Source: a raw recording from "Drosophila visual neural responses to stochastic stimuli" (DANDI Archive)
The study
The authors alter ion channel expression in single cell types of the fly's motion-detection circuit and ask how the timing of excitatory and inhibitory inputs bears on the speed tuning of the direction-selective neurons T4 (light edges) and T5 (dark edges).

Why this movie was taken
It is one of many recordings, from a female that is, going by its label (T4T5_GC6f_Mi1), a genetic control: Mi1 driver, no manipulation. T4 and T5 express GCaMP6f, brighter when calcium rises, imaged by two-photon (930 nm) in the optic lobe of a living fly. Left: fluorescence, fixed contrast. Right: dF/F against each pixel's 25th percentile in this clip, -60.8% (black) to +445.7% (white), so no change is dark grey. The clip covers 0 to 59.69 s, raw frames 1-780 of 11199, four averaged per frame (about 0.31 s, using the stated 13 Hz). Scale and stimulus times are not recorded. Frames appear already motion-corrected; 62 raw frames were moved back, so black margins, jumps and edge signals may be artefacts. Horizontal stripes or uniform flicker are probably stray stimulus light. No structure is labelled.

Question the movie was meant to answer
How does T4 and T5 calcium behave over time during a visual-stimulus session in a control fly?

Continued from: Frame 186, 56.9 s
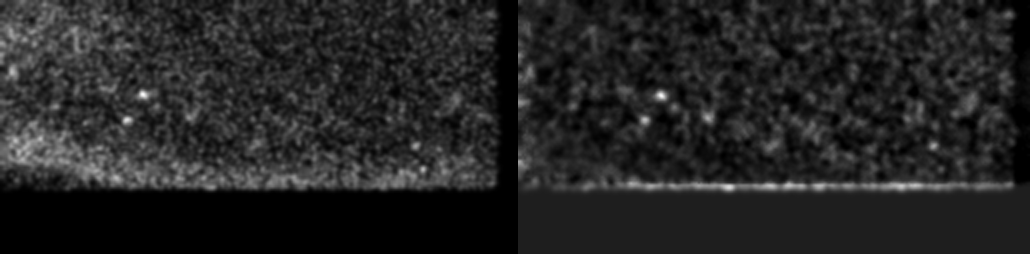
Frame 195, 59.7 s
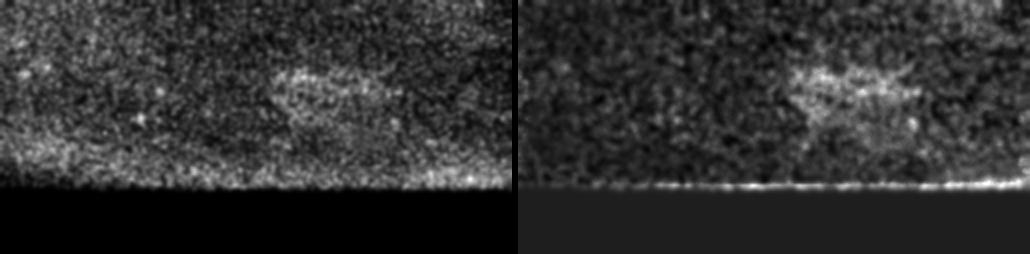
T4/T5 processes mount a fifth calcium response just as the clip ends. No local rise appears through 59.1 s, but stray stimulus light has been climbing since about 57 s, so a light edge acting mainly through T4 is the likely drive. At 59.4 s a diffuse patch brightens well beyond mid-neuropil; by 59.7 s it is broad, strong and centred closer to the densely labelled end, with a fainter rise reaching toward the tissue margin. The two neighbouring compact spots keep their 58.8 s positions, so sideways slip cannot explain the patch. A depth change remains possible, but the patch's breadth and abrupt onset favour calcium entry into many columns together.

The margin farthest from the dense end also brightens in raw fluorescence, as at the start of the first wave, although edge effects inflate its dF/F. Two frames suggest travel toward the dense end but cannot establish it. The place and sequence resemble the first wave's onset 48 s earlier, consistent with a repeating stimulus cycle. The dense end remains quiet.

Between 56.9 and 58.5 s the spots slip away from the dense end and their dF/F falls, so their earlier rise was largely displacement, as well as refocusing, rather than calcium.

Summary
T4 reports local motion of light edges and T5 of dark edges; Mi1 supplies part of T4's excitation (known from other work, PMC7069908). Here their calcium mostly rests, broken by brief responses. Each comes while an even background, stray stimulus light, is changing. It rises from about 9, 32 and 57 s and falls from about 21 and 45 s, so light and dark edges probably alternate. During brightening, fronts with a bright foot on the tissue margin travel toward the densely labelled end (11.4 to 14.5 s) and then away from it (32.3 to 35.1 s), the latter fading at 35.1 s. During darkening, weaker fronts almost without that foot also travel toward the dense end (23.4 to 25.5 s, blurred by focal movement) and away (46.2 to 47.4 s). A fifth response, at 59.4 to 59.7 s, resembles the first at its onset 48 s earlier. The dense end joins the first four weakly. Compact spots change mainly with brain movement.

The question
Partly. In this control fly, T4/T5 calcium rises within about 0.6 s, crosses much of the neuropil in about 1 to 3 s, and decays within about a second. Frames from 11.7 to 13.5 s and 32.6 to 34.8 s best show opposite fronts. Responses recur every 9 to 14 s, and two other control flies respond at nearly the same times, one of them clearly with the same reversal between light-edge fronts, so the stimulus is probably shared. The background suggests edge polarity, hence mainly T4 or mainly T5, but only by inference. Without stimulus times, latency, direction preference and speed tuning cannot be measured, and focal movement distorts some time courses. One control clip cannot show any channel effect.

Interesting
1. Fronts travel both ways for each probable edge polarity: toward the dense end at 11.7 to 13.5 s and 23.7 to 24.9 s, away at 32.6 to 34.8 s and 46.2 to 47.1 s. Different T4/T5 subtypes may serve each direction. Confidence is high for the reversal between the two light-edge fronts, moderate for the weaker dark-edge ones, low for the subtypes. Time-stamped edges and subtype-specific drivers would test this.

2. The marginal foot is strong only while the display brightens, with at most a trace during darkening. The margin may hold T4 dendrites, and the oblique strands at 23.7 and 46.5 s may be T5 axons. Confidence is moderate for the contrast, low for the identities, because focus also changes. T4-only and T5-only drivers would separate them.

3. The dense end is not silent: one oblique strand rises about 30 to 40% in the first three responses and about 20% in the fourth, easily hidden by bright resting indicator. Confidence is moderate. A calcium-independent marker and volumetric imaging would confirm it.

